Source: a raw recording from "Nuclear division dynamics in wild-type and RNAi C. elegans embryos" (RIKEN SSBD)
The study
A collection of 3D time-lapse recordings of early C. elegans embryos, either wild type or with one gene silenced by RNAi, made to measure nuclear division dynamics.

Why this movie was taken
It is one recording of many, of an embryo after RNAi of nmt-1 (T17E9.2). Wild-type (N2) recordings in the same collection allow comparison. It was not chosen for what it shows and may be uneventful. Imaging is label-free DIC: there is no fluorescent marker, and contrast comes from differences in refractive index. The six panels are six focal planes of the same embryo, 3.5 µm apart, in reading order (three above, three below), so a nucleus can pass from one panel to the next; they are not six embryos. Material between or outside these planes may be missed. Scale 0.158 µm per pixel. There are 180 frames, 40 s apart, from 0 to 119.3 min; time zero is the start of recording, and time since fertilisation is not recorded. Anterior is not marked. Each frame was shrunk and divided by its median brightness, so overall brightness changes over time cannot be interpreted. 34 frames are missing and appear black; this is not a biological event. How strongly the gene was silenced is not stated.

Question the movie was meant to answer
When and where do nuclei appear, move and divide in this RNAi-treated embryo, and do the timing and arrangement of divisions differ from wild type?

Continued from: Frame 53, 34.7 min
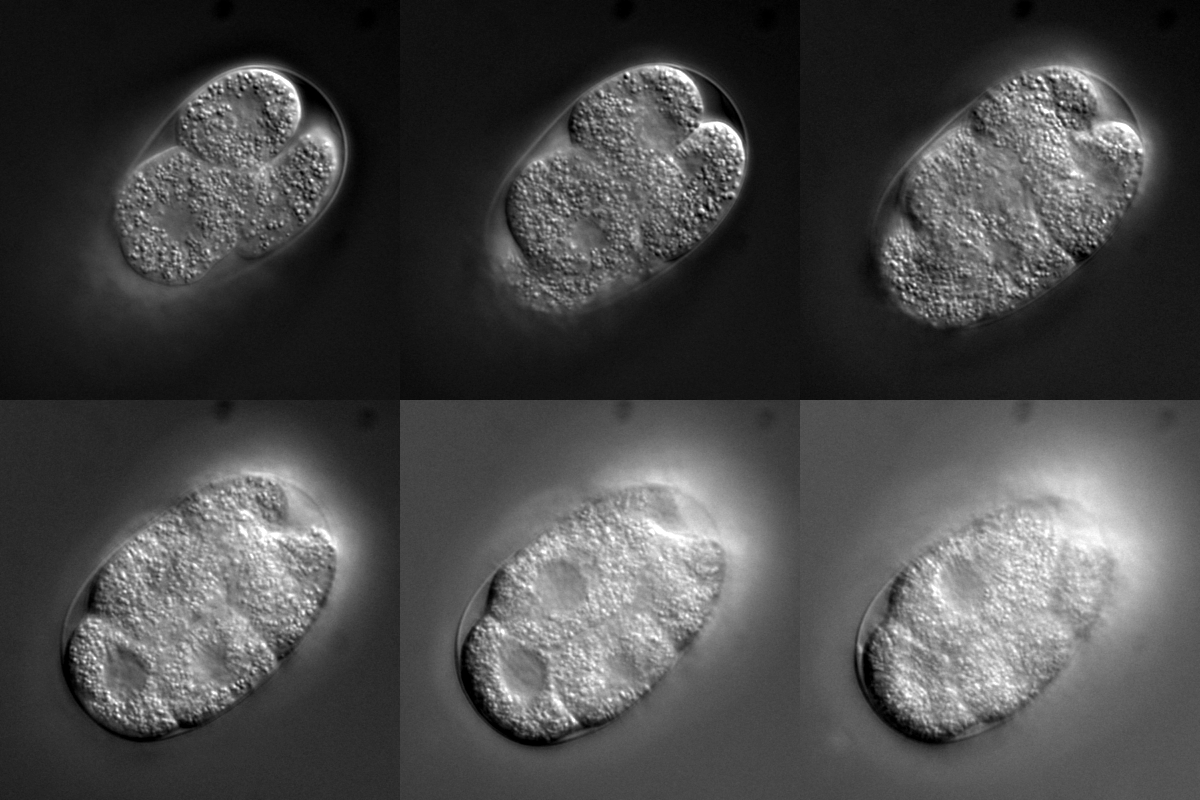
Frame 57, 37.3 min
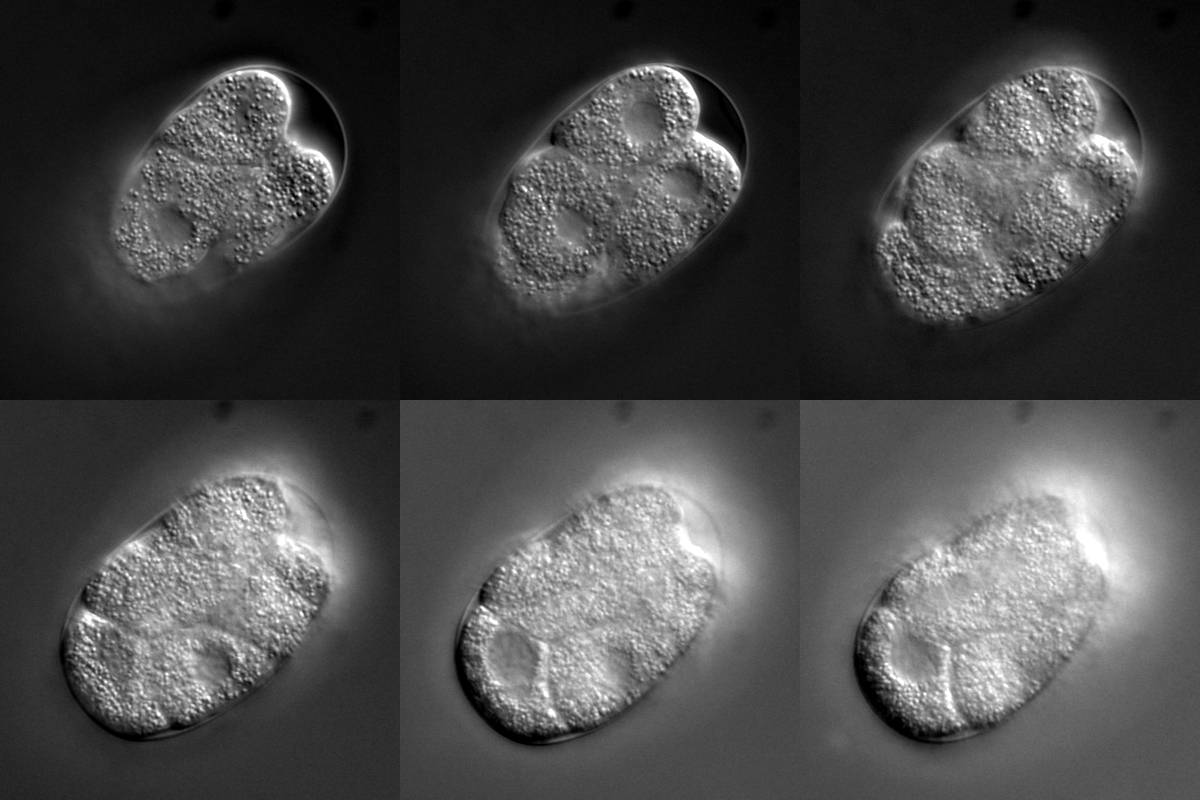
EMS has now entered mitosis, while the four AB granddaughters have finished theirs and are rebuilding nuclei. EMS's round deep nucleus shrank by 35.3 min and lost its outline by 36.0 min, so its envelope was breaking down about two minutes after ABa's furrow appeared, close to the wild-type lag. By 37.3 min the deep planes show a smooth, granule-poor zone stretched roughly along the embryo's long axis. It is probably the spindle region; in wild type, signals from P2 help align EMS's spindle this way. No furrow is visible.

ABa's two daughters now each have a distinct round nucleus. ABp also has two separate nuclei, one shallow over P2 and one deeper beside EMS, which supports its oblique division in depth, although complete closure remains unresolved.

P2 keeps a large, intact nucleus close to its sharpened boundary with its neighbours. The AB, then EMS, then P2 order is therefore holding so far, so lineage-specific cell-cycle timing appears to survive silencing.

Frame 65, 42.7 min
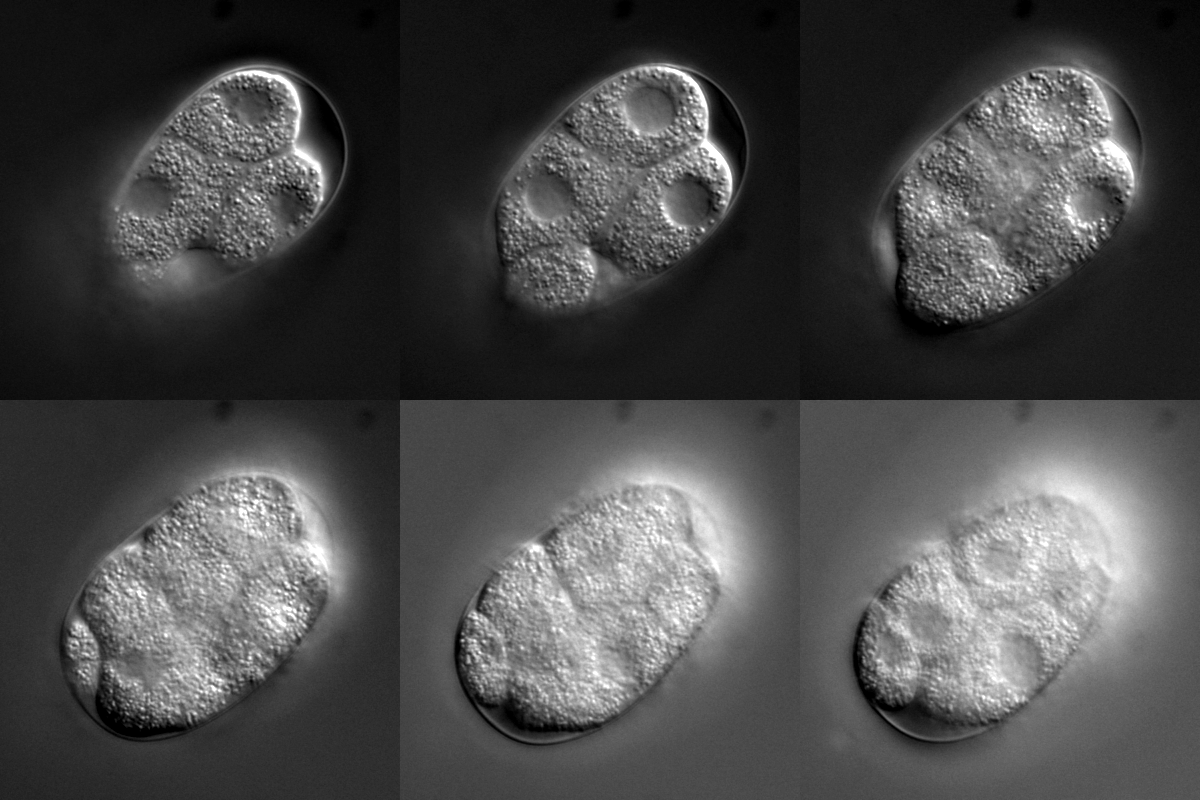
The embryo has reached eight cells: EMS divided first, then P2, completing the AB, EMS, P2 order. At 38.0 min a furrow notched EMS's free surface in the deep planes, confirming its spindle lay roughly along the embryo's long axis. By 40.7 min a boundary separated an anterior daughter, probably MS, from a posterior one, probably E. Both have smooth nuclear clearings by 42.7 min.

P2 kept its nucleus at 38.0 min but had rounded and lost the crisp clearing by 40.7 min, so its envelope had probably broken down. By 42.0 min a cleft left a smaller deep cell beside E, probably P3, and a larger cell, probably C, extending into shallower planes over the posterior. P2 thus divides about three to four minutes after EMS, close to wild type, and the apparent inequality suggests its polarity survived silencing.

The AB granddaughters remain in interphase with enlarged nuclei. No clear defect is evident, though missing frames blur exact timings.

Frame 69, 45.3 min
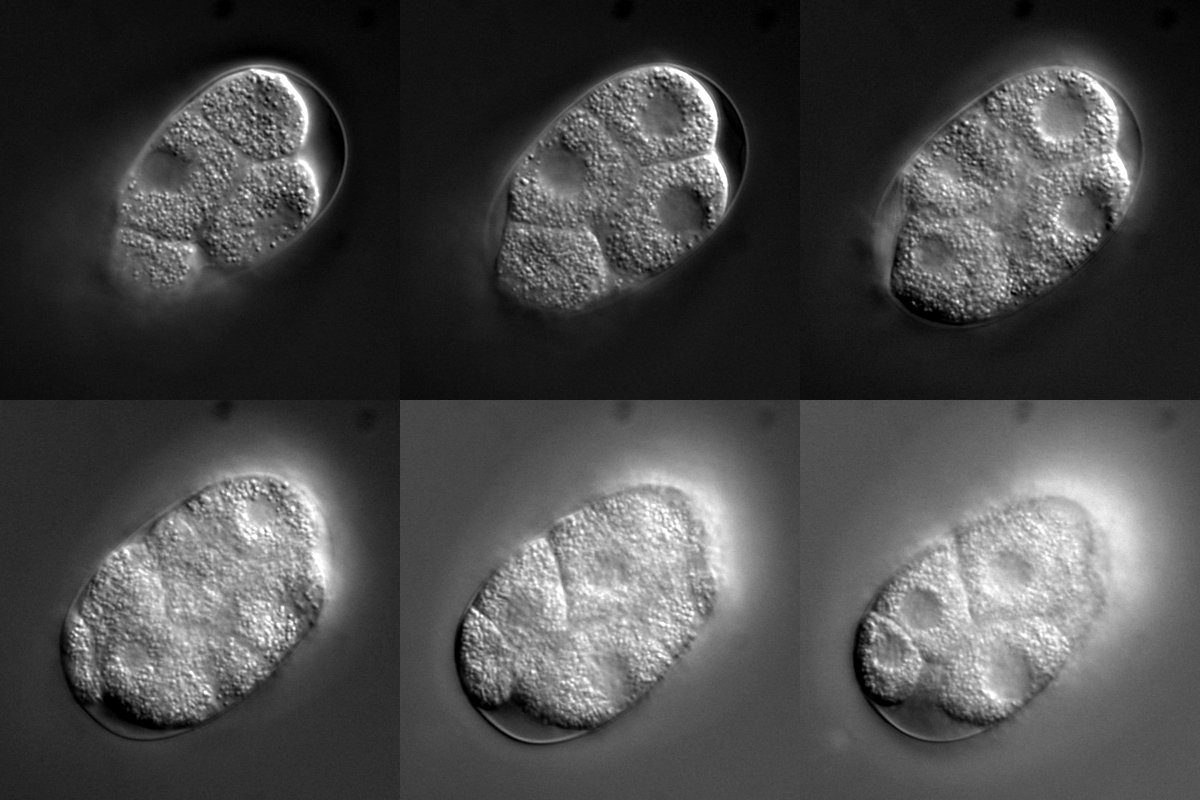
The embryo is in an eight-cell interphase, rebuilding the newest nuclei while its cells rearrange. C's nucleus emerges from a vague patch at 43.3 min to a distinct clearing by 45.3 min, and small P3 now has a sharper boundary around a less distinct clearing. MS and E have crisp nuclei and a clear, straight shared boundary, probably reflecting nuclear import and maturing adhesion after division.

C also spreads into the shallowest plane, filling the gap there and forming a sharp contact with the shallow ABp daughter. That neighbour's nucleus shifts a few micrometres anteriorly, while one ABa daughter's nucleus sinks about one focal plane. C's expansion may push these cells within the shell, although active cortical movements, known in wild type at this stage, could contribute.

The AB granddaughters keep large, intact nuclei about 11 minutes after ABa's furrow. That is not evidence of delay, since their next division would be due only a few minutes later in wild type.

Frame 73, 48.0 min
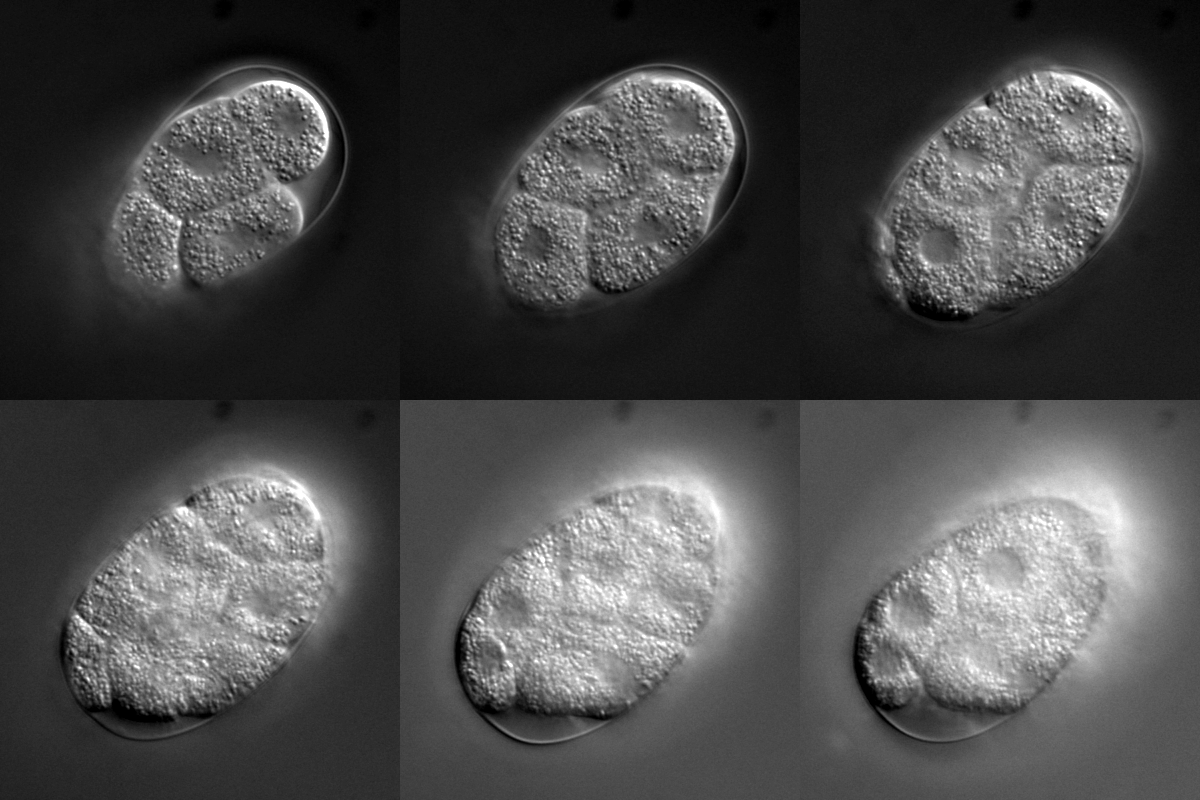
The four AB granddaughters are entering their next mitosis nearly together, about 13–14 minutes after ABa's furrow, as the previous note anticipated. At 46.0 min the shallow AB nuclei are still outlined, but by 47.3 min they have shrunk and lost their edges. By 48.0 min all three shallow AB cells contain smaller, irregular granule-poor zones, and the deep ABp daughter's clearing has also become diffuse. Their envelopes are probably breaking down as spindles assemble, though spindles and chromosomes cannot be resolved and no division furrow is certain.

MS, E and C keep distinct interphase nuclei, so the lineage-specific timing persists. C's nucleus also enlarges and reaches a shallower plane.

The shallow cells shift too: the ABa daughter on the ABp side extends posteriorly and forms a longer, straight contact with C, while its sister on the former EMS side rounds and draws away from the shell at the anterior. Mitotic cortical tension probably contributes, perhaps with active cortical flow. The notch beside the anterior cell may simply mark neighbours rounding apart.

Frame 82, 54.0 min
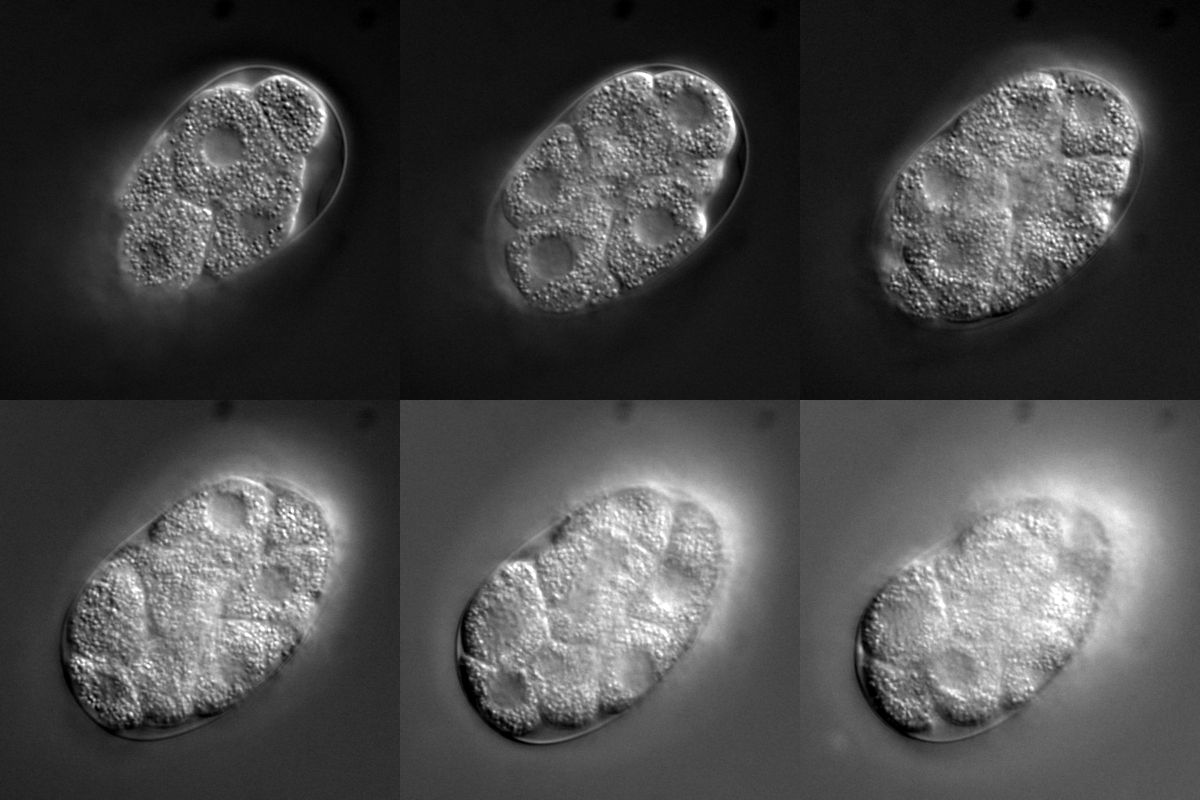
The four AB granddaughters have divided almost together, so the embryo is probably at 12 cells, with eight AB descendants plus MS, E, C and P3. By 49.3 min furrows notch the free surfaces of the ABa daughter on the EMS side and of the deep ABp daughter, so mitosis was already well advanced at 48.0 min. Nuclei reappear from about 50 min and are round and distinct by 54.0 min. Several sister pairs lie at different depths, implying oblique spindles, although not every new boundary is resolved.

MS is now probably in mitosis: its nucleus fades after 50.7 min, leaving a broad granule-poor zone in the deep planes. E's clearing has also become diffuse, so it is probably entering mitosis too, without a furrow yet. C and P3 keep intact nuclei, preserving the lineage order expected in wild type.

C's nucleus shifts to a shallower plane as its neighbours divide, and the deep ABp daughters spread into the gap under the shell. Crowding probably contributes to both. No clear defect is visible.

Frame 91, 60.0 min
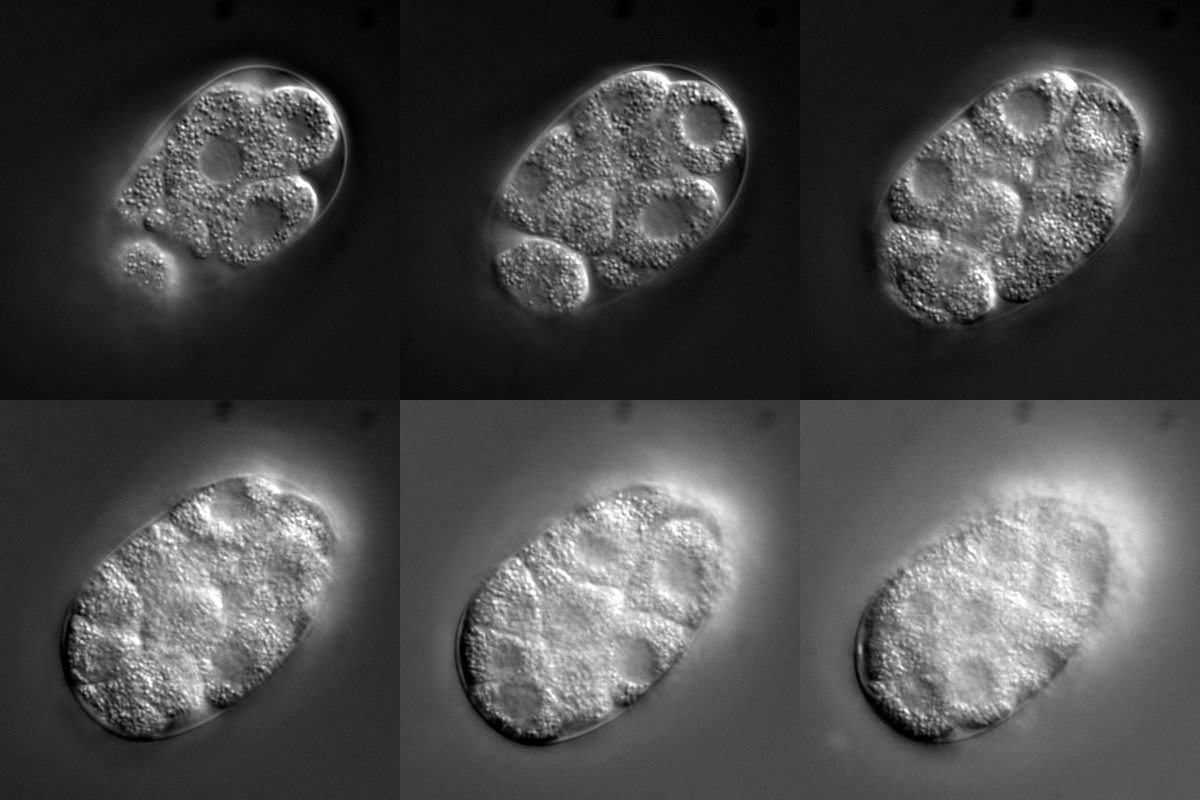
MS and then C have divided, with E probably dividing too, so the embryo is nearing 15 cells: eight AB descendants, two daughters each of MS, E and C, plus P3. At 54.7 min a cleft cuts in from the free surface across MS's granule-poor zone in the deep planes, confirming mitosis. By 57.3 min smooth clearings mark re-forming nuclei there. E's region rounds and subdivides over 56–57.3 min, but I cannot assign each daughter confidently.

C keeps a crisp nucleus until about 57 min, while its cell rounds up. The clearing blurs at 58.0 min as the envelope probably breaks down, and by 60.0 min a deep cleft separates a rounded posterior daughter from one wedged among neighbours. C thus follows MS by about five minutes, preserving the lineage order.

AB nuclei remain intact and large, so these cells are still in interphase. The anterior pair round apart, opening a notch. P3's nucleus probably persists in the deep posterior. No clear defect is visible.

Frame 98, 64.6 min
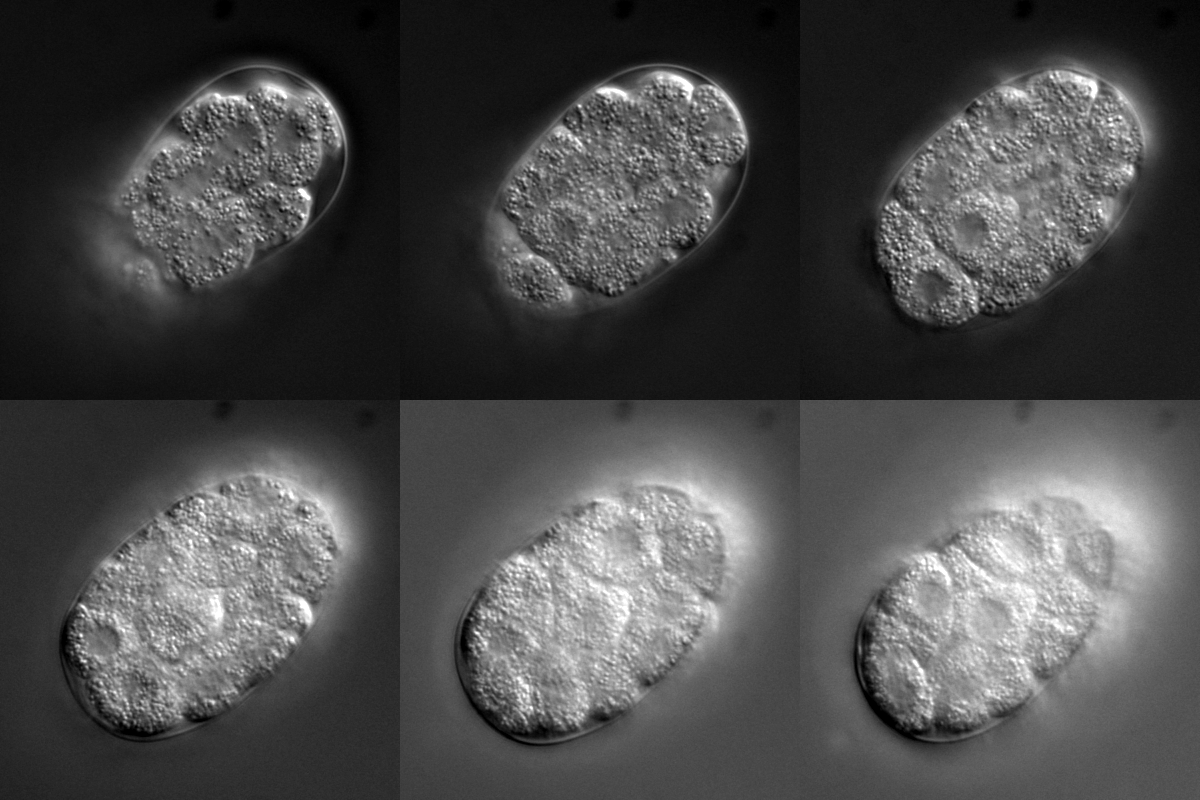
The AB lineage is entering its next synchronous cleavage, probably taking the embryo from about 15 cells toward 23 if all eight AB cells divide. Their large nuclei are still crisp at 61.3 min, then lose their outlines over 62.6–63.3 min as the envelopes probably break down. By 64.0–64.6 min the shallow cells hold stretched granule-poor zones, probably anaphase spindle regions, and notches lobe their free surfaces against the shell. That is about 15 minutes after the previous AB furrows, so the cycle has lengthened only slightly, as in wild type.

The posterior and inner cells are out of phase. The posterior C daughter rebuilds a nucleus by about 61–62 min and a central neighbour by about 63 min; other clear nuclei persist in the deepest plane. A cleft deepening beside the posterior cell may be a late C furrow or a deeper neighbour rising, so my assignment of C's daughters is provisional.

Shallow cells also spread posteriorly, closing the gap near C's daughter. No clear defect is visible.

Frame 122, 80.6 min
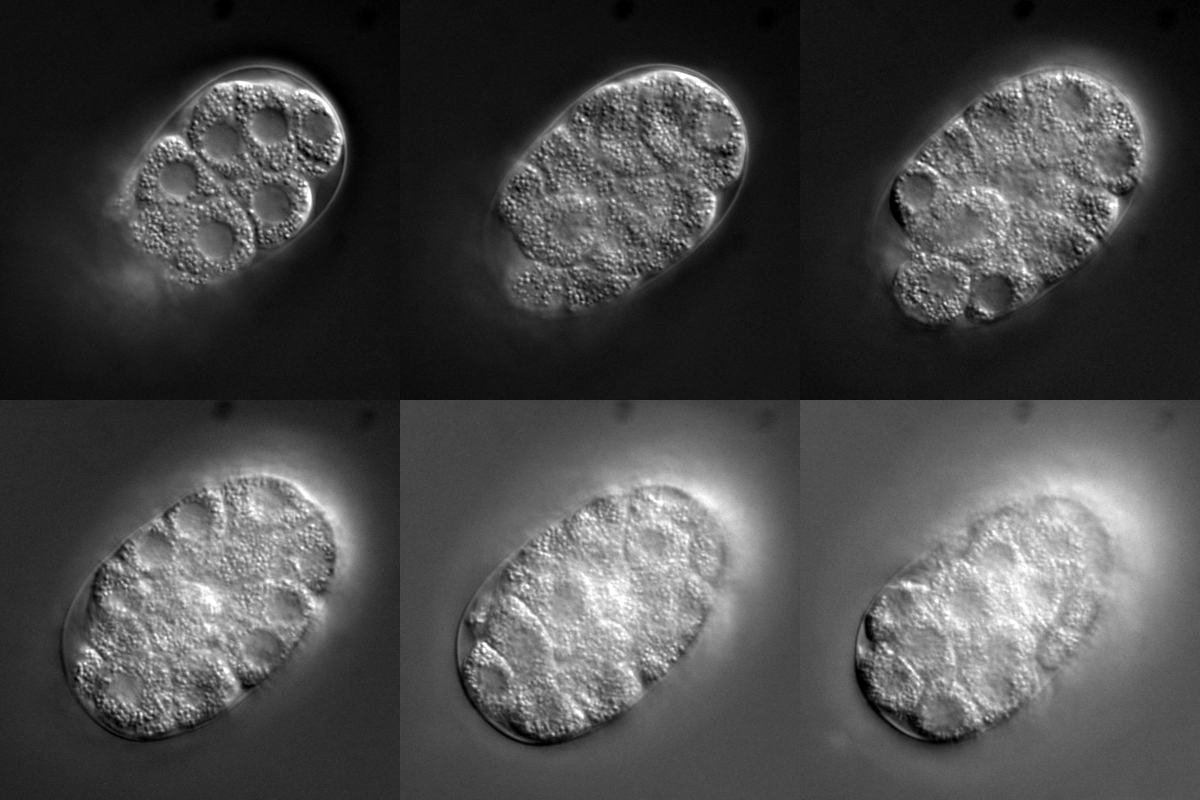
The eight AB descendants have finished dividing and are now in a longer interphase, with internal lineages cycling separately. Shallow nuclei re-form by 67.3 min, are round by 70.0 min and remain large and crisp at 80.6 min, about 16 minutes after anaphase. Wild-type AB cycles also lengthen here, so this is not evidence of delay.

P3 probably divided too: one posterior deep clearing at 64.6 min is replaced by two small neighbours by 67.3 min, perhaps D and P4, giving about 24 cells. A large deep nucleus then fades near 75 min and smaller ones lie there by 77–79 min. This is 20–22 minutes after MS's furrow, close to the 22–24 minute wild-type cycle of MS daughters [PMC4152275], so MS daughters are probably dividing.

The large central cell, probably the C daughter left wedged among neighbours, keeps its nucleus through 79.3 min; at 80.6 min both it and its posterior sister have blurred clearings, about 20 minutes after C's furrow. They are probably entering mitosis together.

A slit opens between the central cells at about 70–73 min, probably the small blastocoel. One deep nucleus, perhaps an E daughter, stays distinct from 66.7 min and shifts about 4 µm toward the centre. At 80.6 min it is only beginning to leave the deepest plane, so gastrulation may be starting.

